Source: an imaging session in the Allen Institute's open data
# Two ways to drink and one way to quit: twenty motor cortex neurons in a brain-computer interface task

A mouse was asked to pull a water spout towards its mouth by activating one neuron in its motor cortex. It did this well, earning 70 rewards in the first 71 recorded trials. The surprises came from the neurons around the chosen one, which had no control over the spout.

One surprise came after each success. Sometimes the spout ran on by a step or two and stopped about 0.7 mm closer to the mouth. That small difference predicted which of two sets of neurons was active for the next five seconds.

The other unfolded over minutes. One neuron fired almost constantly while the mouse rested, and fell silent when it worked. Halfway through the session this cell began to return in the pauses between trials, even as performance reached its best. About four minutes later the mouse quit.

## The circuit and the task

Layer 2/3 of primary motor cortex receives signals about touch and body position, along with input from the thalamus and other cortical areas. Its excitatory neurons connect to one another and to the deeper cells that send commands out of the cortex. In ordinary behaviour it is hard to say what any one of them contributes. A brain-computer interface fixes that contribution by rule: one neuron, the target, moves a machine.

The mouse was a head-fixed male, nearly six months old. Its excitatory neurons made GCaMP6s, a protein that brightens when a cell fires and then fades slowly. A two-photon microscope viewed cells about 125 micrometres deep, 19 times a second. The experimenter outlined 21 regions. Two had nearly the same signal and count here as one, leaving twenty presumed cells. Activity is given as percentage brightness above each cell's baseline.

Each trial began with the spout withdrawing and, 0.2 seconds later, a tone: the cue. The target's brightness then drove the spout forward in steps of 0.68 mm. If the spout covered 6 mm within ten seconds, a lick released water. The next trial waited until the target had been quiet for half a second, and usually came six seconds after the reward. The spout's steps followed the target's fluctuations by about 60 milliseconds.

The recording covers 77 trials in twelve and a half minutes, plus seven minutes of earlier rest. The mouse had already earned 20 rewards that afternoon in blocks without saved traces, the first 11 apparently with this same target. Those blocks ended in 16 straight misses, probably with a different target. The program also commanded a period of blue light, beginning 2.3 seconds after each reward and lasting one to four seconds. The records do not establish whether that light was delivered or could stimulate any cells.

## 1. The target fired with a group it already belonged to

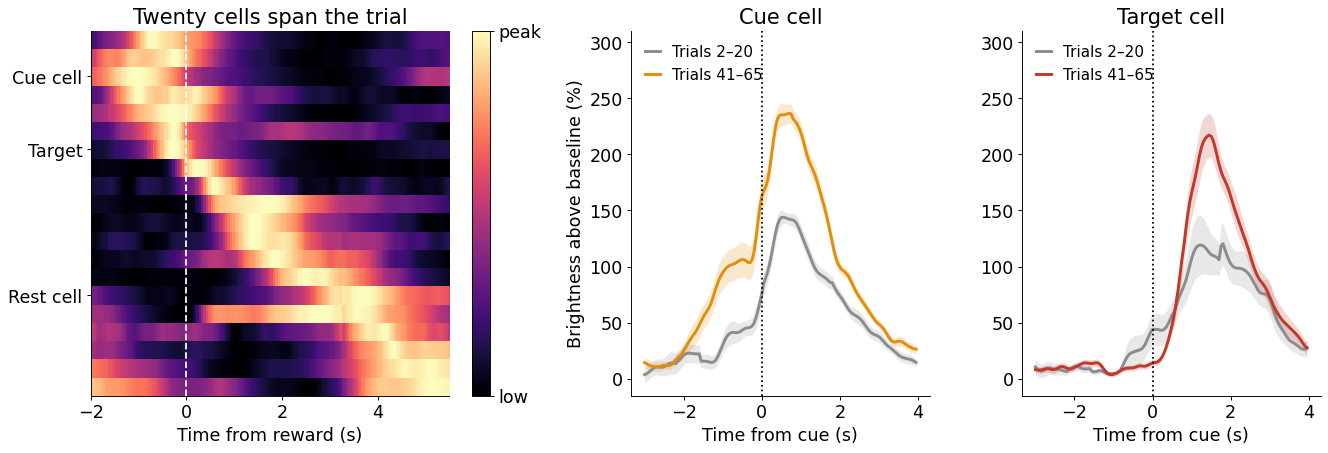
Every one of the twenty cells had a repeatable place in the trial, beyond what chance timing would give. The left panel orders the cells by their peaks on half of the trials and shows their activity on the other half. The two orders agree closely (rank correlation 0.96). Seven cells peaked while the spout approached, and thirteen peaked during drinking or the pause that followed. These cells were picked by hand, so the layer as a whole may be far less involved.

Among the approach cells, one rose early and strongly. It jumped as the spout withdrew, and again about 0.2 seconds after the tone. Call it the cue cell. Three partner cells reached half their responses within about half a second of the tone, and the target followed at about 0.6 seconds.

This group also existed outside the task. At rest the target produced only five large bursts in seven minutes, against nearly seven a minute while the mouse worked. Yet its four closest companions were the same in both conditions: the cue cell and the three partners. Their correlations with the target were 0.23 to 0.58 at rest and 0.36 to 0.62 in the task. At rest no other cell had a positive correlation above 0.11, although all these resting values depend on few events.

The likely explanation is that the mouse called up an existing pattern, perhaps a familiar movement, that happened to include the target. Shared input would produce this grouping as readily as connections among the five cells.

## 2. The target grew with practice, and its partners did not

Between trials 2–20 and trials 41–65, the median time to bring in the spout fell from 2.5 to about 1.8 seconds, with the rules unchanged. Without three early trials stalled by lost signal, the starting value is 2.4. The target's average activity over two seconds following the cue rose from 108% to 149%. Its three partners changed little, by −20 to +11 points. The group did not simply grow louder together.

The cue cell brightened too, by 71 points, though not reliably more than the target. In the middle and right panels above, both peaks rise by about 95 points. Much of the cue cell's gain was in place before the trial began: its level just before the cue went from 34% to 96%.

The cue cell's gain may be optical. Around trial 22 the focal plane shifted by about two micrometres, and the cell's response jumped at the same moment. It had made three quarters of its gain by trials 21–40. Another approach cell fell from 76% to 30%, mostly at that same point. The target made about half of its gain later, under steady focus.

Other work on this task found that the target gains more than most neighbours, and that changes in connectivity concentrate in neurons active before the trial starts (Daie and colleagues, 2026 preprint, PMC12991118). The cue cell resembles those preparatory neurons, since it often rose during the last two seconds of the pause. It may have tracked the regular pause, or used the end of the light period as a warning. But a higher level before the cue did not predict a faster trial (correlation −0.13).

## 3. Less than a millimetre separated two patterns of activity after reward

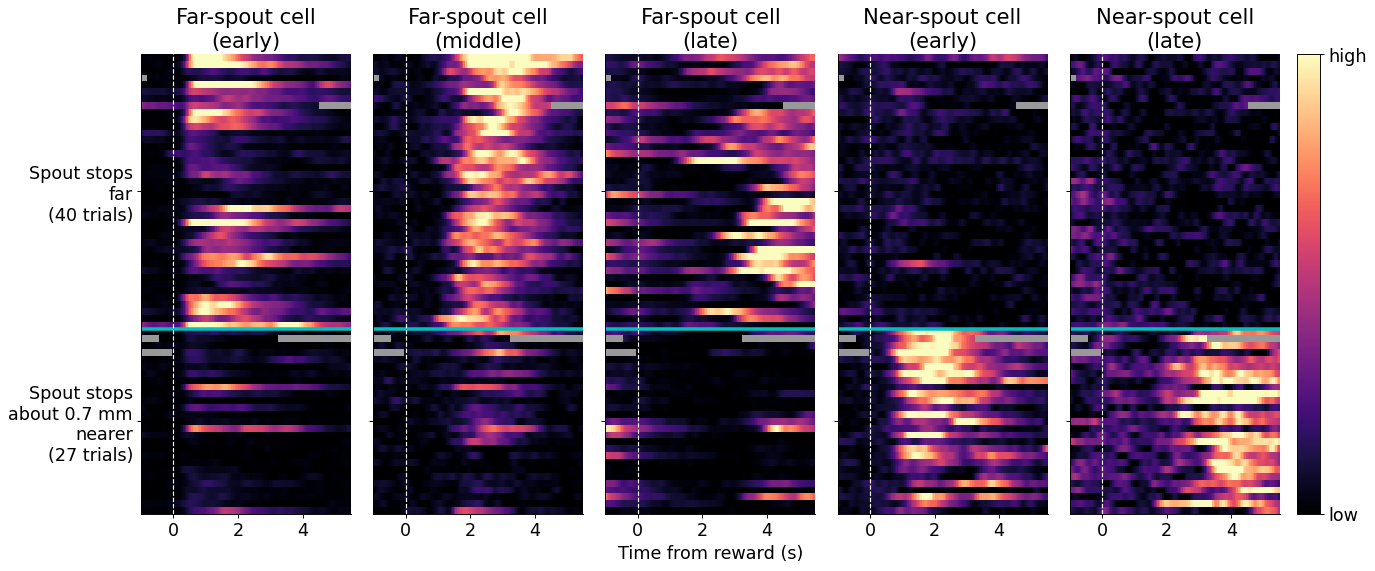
Nine steps brought the spout just within the rewarded zone, and on 42 trials it stopped there. On 28 others the target drove extra steps before the rewarded lick, leaving the spout an estimated 0.7 to 0.8 mm nearer. The water valve opened for the same time in both cases. The tongue registered the difference: each contact lasted a median of 41 milliseconds at the far position and 54 at the near one. The number of licks was similar, about 14 against 15.

The cortex responded very differently. Six cells clearly preferred the far spout and three the near one. The figure shows five of them, with one row per trial and grey marking lost signal. After a far reward, one cell rose at about 0.4 seconds, another at 1.7 seconds, and a third peaked after four seconds. They averaged 224%, 165% and 193%, against 62%, 50% and 32% after a near reward.

A near reward recruited a different succession. One cell rose at about 0.8 seconds and averaged 96%, against 16% at the far spout. Another peaked around four seconds and averaged 64%, against 6%.

The trials fell into two clusters with little in between. Of 67 rewards with usable signal, all 40 at the far spout produced the far pattern. Of 27 at the near spout, 24 produced the near pattern and three, oddly those with the most steps, gave a mixture. The difference outlasted the main bout of licking, which typically ended within two seconds. Activity four to five and a half seconds after reward still identified the spout's position on 63 of 66 held-out trials. Shuffled positions gave about 34.

Near stops tended to follow faster trials and larger target bursts, so these cells might have been reporting how well the mouse had done. Position explains them better. Leaving aside the three mixtures, all 16 fast trials that ended far gave the far pattern, and all seven slow trials that ended near gave the near pattern. All 32 trials with overlapping burst sizes also followed position. Measured brain displacement did not differ between the patterns. The two kinds of trial were interleaved throughout the session, which rules out slow drift.

Cells that look like reward cells in an average were therefore sensitive to the physical circumstances of drinking. The probable cause is a different reach of the tongue, a different posture, or a different touch on the face. The spout stayed in place through the pause, so the lasting difference need not be a memory. A guess is that each position sets off its own chain of mouth and paw movements.

This also bears on learning. Motor cortex pyramidal cells habituate to reward over a week of conditioning (Lee and colleagues, 2022, PMC8856656). The early far-spout cell seemed to do so within minutes, falling from 219% in trials 2–20 to 112% in trials 41–65. But near stops rose from 5 of 19 rewards to 13 of 24, which explains part of the fall. At the far spout alone, the response dipped by about 60% in trials 21–40 and then recovered, reaching 379% on the last five far rewards.

One far-preferring cell stood apart. It reached half its response 0.16 seconds before the rewarded lick, and it fired strongly on the single mid-session miss, with no water and no tongue contact. It may signal an attempt to reach the spout.

## 4. The winning burst came with a shake

As the spout approached, the target's brightness flickered four to five times a second. It sometimes fell most of the way to baseline within a tenth of a second, much faster than this indicator can fade. The image must have been moving. Other cells flickered at the same moments, some in step with the target and some in opposition (correlations up to +0.37 and −0.34).

At matched brightness, the flicker amounted to 16% of the target's signal during the approach. It was 8% during drinking, and 7% during bursts at rest or between trials. Trials with more flicker were faster (correlation −0.61 with trial time), as either greater effort or more closely packed steps would predict.

The burst itself appears to be real firing. Smoothing away the flicker leaves 94% of the signal that drove the spout. More tellingly, the cell remained about 100% above baseline half a second after reward, when the shaking had subsided, and this afterglow also grew with practice.

The machine caused at least some of the shaking. Steps of the spout set other cells' brightness ringing about 11 times a second, even during the final misses. The target's slower flicker was also confined to moments when the spout was stepping. It could reflect a rhythmic movement by the mouse, or a loop in which brightness moves the spout and the spout jolts the image. The shake therefore does not reveal how the mouse activated its neuron.

## 5. A cell of the resting state returned long before the mouse stopped

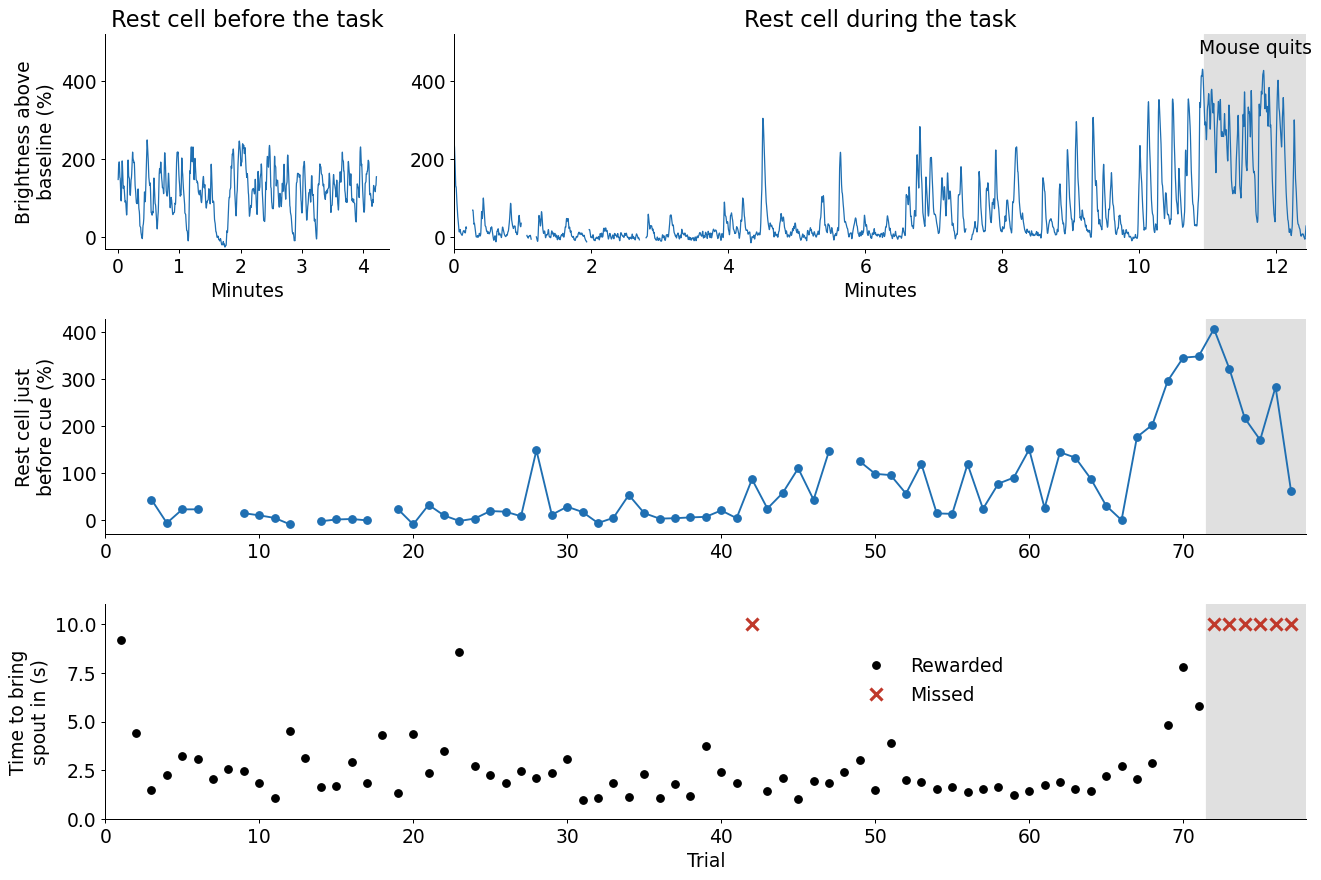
One neuron behaved as the opposite of the target's group. At rest it was active, meaning more than 50% above baseline, for 82% of the time. It tended to pause when the target burst (correlation −0.36). It was bright when the task began and faded to near baseline within about four seconds of the first cue. During trials 2–20 it was active only 6% of the time, and during trials 21–40 only 11%.

Then it came back. It was active for 48% of the time in trials 41–65, the mouse's fastest long stretch. It typically switched on about two seconds after a reward, as licking ended, and faded during the next attempt. It was active before 2 of the 34 measurable cues up to trial 40, and before 16 of the next 24. The change came at about trial 42, thirty trials before the mouse quit. Once the mouse had quit, the cell was active 84% of the time, as it had been at rest.

A change of focus is unlikely to explain this, because the focal plane held nearly steady from trial 23 to trial 65. Nor does the cell need the blue light. It fired throughout rest, and 14 of its 26 clear onsets after reward came before the light command.

The cell did not forecast individual trials. Through trial 65, its level before the cue was unrelated to the speed of that trial once the slow trend was allowed for (correlation 0.03). Licks per reward fell from 18 to 13 as the cell returned, but the two shared only that slow trend.

Neurons that prefer stillness are known in motor cortex. In the whisker area, about half of recorded layer 2/3 neurons reduce their firing as whisking begins (Sreenivasan and colleagues, 2016, PMC5196025). In deeper motor cortex, movement quietens some cells by damping the voltage fluctuations that make them fire (Schiemann and colleagues, 2015, PMC4451462). This session adds a time course. A plausible guess is that the thirsty mouse stayed tense through the early pauses, and later relaxed between efforts as it became sated or practised. On that view the cell reports moments of stillness, and good performance can conceal a large change in how the animal spends its pauses.

## 6. The response to the cue came apart in stages

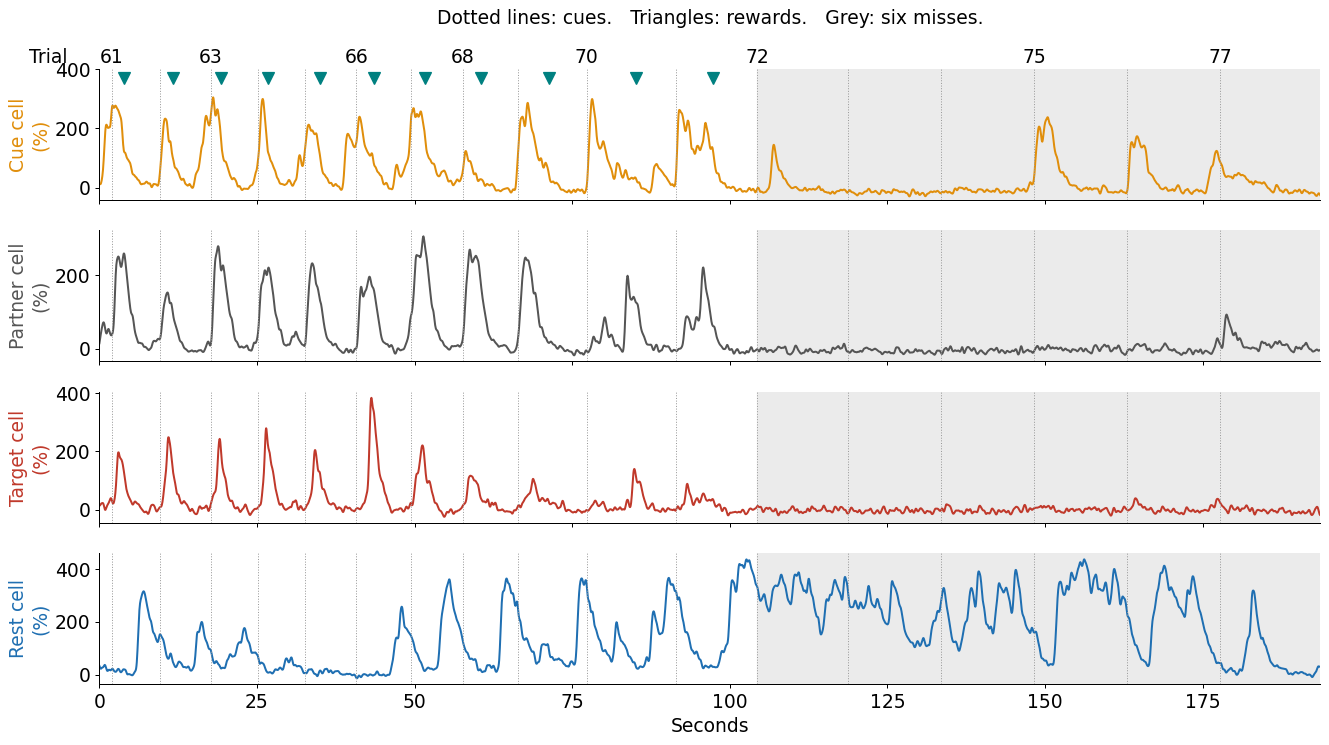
The mouse's last twelve trials show the group failing roughly in the reverse of its firing order. The target went first. In trials 66–69 its bursts came later or were smaller, and its activity following the cue averaged 84%, down from 149%, though equally weak runs had occurred early in the session. The strongest partner was undiminished, at 211% against 171% earlier. So was the cue cell, at 200% against 223%.

In trials 70 and 71 the partners lost their prompt response too, the strongest falling to 30%. The cue cell no longer anticipated the trial's start, but it still answered it fully, at 252%. The rest cell was now about 350% above baseline when the cue arrived. The mouse eventually earned both rewards, taking 7.8 and 5.8 seconds.

Six misses followed, in which the spout advanced at most five steps and was never licked. The target produced no large burst. In twelve of the twenty cells, fluctuations shrank to about a quarter of their working size or less. The rest cell was the only one whose average brightness rose, to 2.3 times its working level. Even then the cue cell promptly answered two of the six cues, on trials 75 and 76, and the rest cell dipped as it did so.

The start of a trial could therefore still sometimes reach this patch of cortex after it had stopped recruiting the target. A plausible mechanism is a loss of the motivational drive that turns an alerting signal into action. A late-firing cell that needs the full effort would be the first to drop out. Satiety after 90 rewards that afternoon is the obvious candidate, but fatigue or drowsiness would look similar. This was one episode, and its middle stage rests on two trials. It may have been temporary: the recording ended after 90 seconds of misses, as the partners stirred and the rest cell faded.

## 7. Little carried over into the next attempt

Although the spout's position shaped activity through the pause, it left no detectable mark on the next attempt. Through trial 65, the mouse took a median of 1.9 seconds after a near reward and 2.0 seconds after a far one. A near stop was followed by another on 12 of 28 occasions, and a far stop by a near one on 15 of 40. Allowing for the slow trend, neither the target nor the cue cell responded reliably differently, and one trial's speed did not predict the next trial's (correlation −0.08).

The one hint of an aftereffect followed the isolated miss at trial 42. On the next trial the target gave one of its two largest responses, and the spout arrived in 1.4 seconds. A single case cannot establish a rebound after failure.

The simplest account is that each new trial, by withdrawing the spout and launching the same action, resets the fast activity of this circuit. What accumulated was slower: a stronger target, and a resting cell that filled more and more of the pauses. These are observations of twenty selected cells in one mouse, without a view of its body. They suggest that even when a single neuron earns the reward, its neighbours remain occupied with how the animal reaches, drinks and rests.

